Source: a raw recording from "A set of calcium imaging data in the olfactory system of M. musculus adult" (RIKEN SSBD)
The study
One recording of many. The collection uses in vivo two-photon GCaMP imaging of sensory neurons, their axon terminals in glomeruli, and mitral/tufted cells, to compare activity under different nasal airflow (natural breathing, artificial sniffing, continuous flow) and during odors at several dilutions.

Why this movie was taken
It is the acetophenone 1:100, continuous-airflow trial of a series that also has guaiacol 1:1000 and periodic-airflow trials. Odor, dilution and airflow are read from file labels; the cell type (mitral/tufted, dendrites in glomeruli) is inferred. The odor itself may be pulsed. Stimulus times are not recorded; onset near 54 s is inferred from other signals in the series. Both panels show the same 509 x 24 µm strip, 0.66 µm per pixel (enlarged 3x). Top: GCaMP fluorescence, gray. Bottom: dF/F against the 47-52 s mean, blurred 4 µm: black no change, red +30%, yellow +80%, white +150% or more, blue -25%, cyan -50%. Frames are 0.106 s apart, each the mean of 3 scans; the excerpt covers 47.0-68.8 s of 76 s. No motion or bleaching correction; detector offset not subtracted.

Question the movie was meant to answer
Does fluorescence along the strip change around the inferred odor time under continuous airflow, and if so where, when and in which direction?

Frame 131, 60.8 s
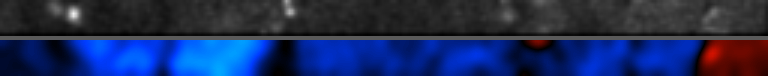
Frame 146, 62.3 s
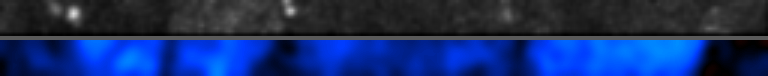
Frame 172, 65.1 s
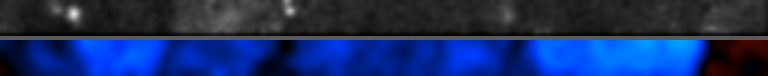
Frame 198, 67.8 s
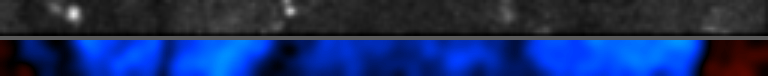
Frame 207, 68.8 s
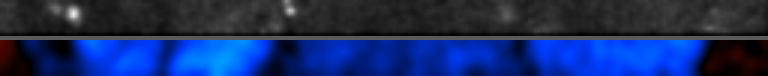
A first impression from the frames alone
The patch partly recovers and then sinks again seconds after the bursts end, while neighbors stay low. Seen: the patch goes from about -35% to -11% around 64 s, stays partly recovered to about 65.6 s with a brief dip, then returns to about -30% by 67.8 s; the far end, middle and tissue across the gap hardly change. Notes: a second acetophenone trial repeats it on nearly the same schedule. Inference: a time-locked late wave in one glomerulus, such as a sensory off-response, a second odor arrival, or waxing and waning inhibition, that no simple monotonic recovery explains.

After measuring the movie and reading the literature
One silenced glomerulus partly recovers, then quiets again
After about six seconds of acetophenone pulses, one patch of a mouse's olfactory bulb fell well below its resting calcium level, recovered about halfway some four seconds after the last pulse, and sank again, in both acetophenone trials available, while the other three suppressed regions in view did not do this.

The decisive tests are missing: no varied odor duration, no valve or flow log, no sensory-terminal imaging, no third acetophenone trial. What follows is a repeatable observation with an untested cause.

Calcium signals, inferred to come from mitral/tufted dendrites, follow about ten acetophenone bursts between roughly 54.5 and 60.2 s. Four regions end below their resting level: the patch beside the dark gap, the tissue across the gap, the middle, and the right glomerulus. Only the patch, about 70 µm wide, then changes course. On the color scale it goes from about -36% at 61-62 s to -13% near 64.2 s and back to -34% at 68.8 s. The change is two to three times the largest range of one-second blocks in its own baseline. All 16 wave frames lie above every trough and late frame, in both acetophenone trials.

The trials' waves correlate at 0.99 with a 0.32 s lag; their odor bursts are 0.15 s apart. Relative to the bursts, the timing thus differs by about 0.2 s. Guaiacol gives nothing comparable in three of four trials and a weak, partly shared bump in one, but it barely suppresses this patch and so is a weak control.

Processing did not make it. A fixed baseline per pixel and averaging over 0.1 s cannot create a wave lasting seconds. Puncta do not show it, and the dark gap barely does; texture within the patch is preserved, against a large focus shift. The excerpt ends before the patch settles.

My reading is a trial-locked break in post-odor suppression in one glomerulus. Several results limit it. The peak stays below baseline, so this is not an overt off-burst. Fast fluctuations, once divided by brightness, rise clearly in one trial and hardly in the other, so resumed firing is not shown. The right glomerulus moves slightly the opposite way; returning lateral inhibition would fit that, but two slow curves prove nothing. Two trials with nearly equal onsets cannot separate odor offset from odor onset or the recording clock. Changed sensory drive is the strongest rival, then an unlogged odor or flow event that only this glomerulus senses, then coincident spontaneous waves.

Off-responses and suppression in bulb neurons are known. The nearest paper opened, PMC4219419, reports occasional mitral off-responses. What remains is the sequence of suppression, half recovery and renewed suppression, in one glomerulus, one odor, two trials. The probable source paper could not be read and may already plot it.

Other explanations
1. Change in sensory-neuron drive to this glomerulus, including a sensory off-response (about 20%). For: one patch, repeatable; MT suppression nearly always accompanied by reduced glutamate signal in PMC8059884. Not testable here: no terminal imaging.

2. Second odor arrival, valve or airflow event near 63 s (about 12%). For: same schedule twice, no log. Against: the strongly driven right glomerulus moves the other way (-0.07 to -0.08); guaiacol trials, presumably on the same schedule, show nothing comparable. An event only this glomerulus senses is not excluded.

3. Spontaneous slow wave or prolonged mitral bursting (about 10%). For: the patch fluctuates at baseline (SD 0.08 per frame), only 7 s of baseline seen, n = 2; anesthetized mitral cells burst slowly. Against: alignment within about 0.2 s in both trials.

4. Motion, focus, bleaching, hemodynamics, processing (about 3%). Against: confined to one patch, non-monotonic, absent in puncta. Texture inside the patch stays correlated between trough and wave (0.91, 0.90), as in unaffected regions (0.84-0.89); a small z-shift cannot be fully excluded. Hemodynamics not tested.

Processing: dF/F divides every frame of a pixel by one fixed baseline; it cannot make a hump in time. Averaging 3 scans (0.106 s) cannot make a wave lasting seconds. The gray panel shows it independently of the color map. The excerpt's end does limit it: whether the patch later recovers or oscillates is unseen.

Correlate only: right glomerulus and far left creep up while the patch falls, compatible with returning lateral inhibition, not evidence of it.

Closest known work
Nearest opened: PMC4219419 (passages): 2-photon imaging; mitral cells occasionally show off-responses, none detected in almost 1000 external tufted cell-odor pairs. Same: late activity after odor in output neurons. Differs: single cells; no suppression, half recovery and re-suppression of one glomerulus in the passages read. That sequence at a repeatable latency is all that is left as new.
PMC3578271 (passages): offset responses in 2% of responding glomerular regions, 3% of juxtaglomerular cells. Differs: transient at offset, not about 4 s later inside an undershoot.
PMC8059884 (passages): MT suppression accompanied by reduced glutamate input; supports the sensory rival.
PMC3610170 (passages): sniff bursts in awake mice can mimic offset responses. Differs: here airflow is imposed (from the label) and one patch responds.
PMC4254087 (passages): slow spontaneous mitral bursts, typically over 100 s, asynchronous between neighbours.
PMC13116878 (passages): glomerulus-specific basal activity.
PMC10157098, PMC8275716, PMC4585128 (keyword look-ups): nothing relevant matched.
Patterson et al. 2013 on odor afterimages: cited in a check, not opened; a lead only.

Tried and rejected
Duplicate frames, saturation: excluded. Lateral drift: at most 0.2 px, one-way. Focus change: texture inside the patch is preserved. A few bright neurites: rejected, the interior moves together. General feature of recovery: rejected, 3 of 4 suppressed regions lack it, and the middle region's guaiacol undershoot has no such hump. Breathing-like rhythm in the wave: not found, spectral peaks vary. Return of fast activity as proof of resumed firing: dropped, largely explained by brightness. The 'brief dip': ordinary fluctuation. Separate finding: after guaiacol the right glomerulus stays raised and fades by about 68 s in 4 of 4 guaiacol trials, so slow post-odor activity is not unique to this patch.

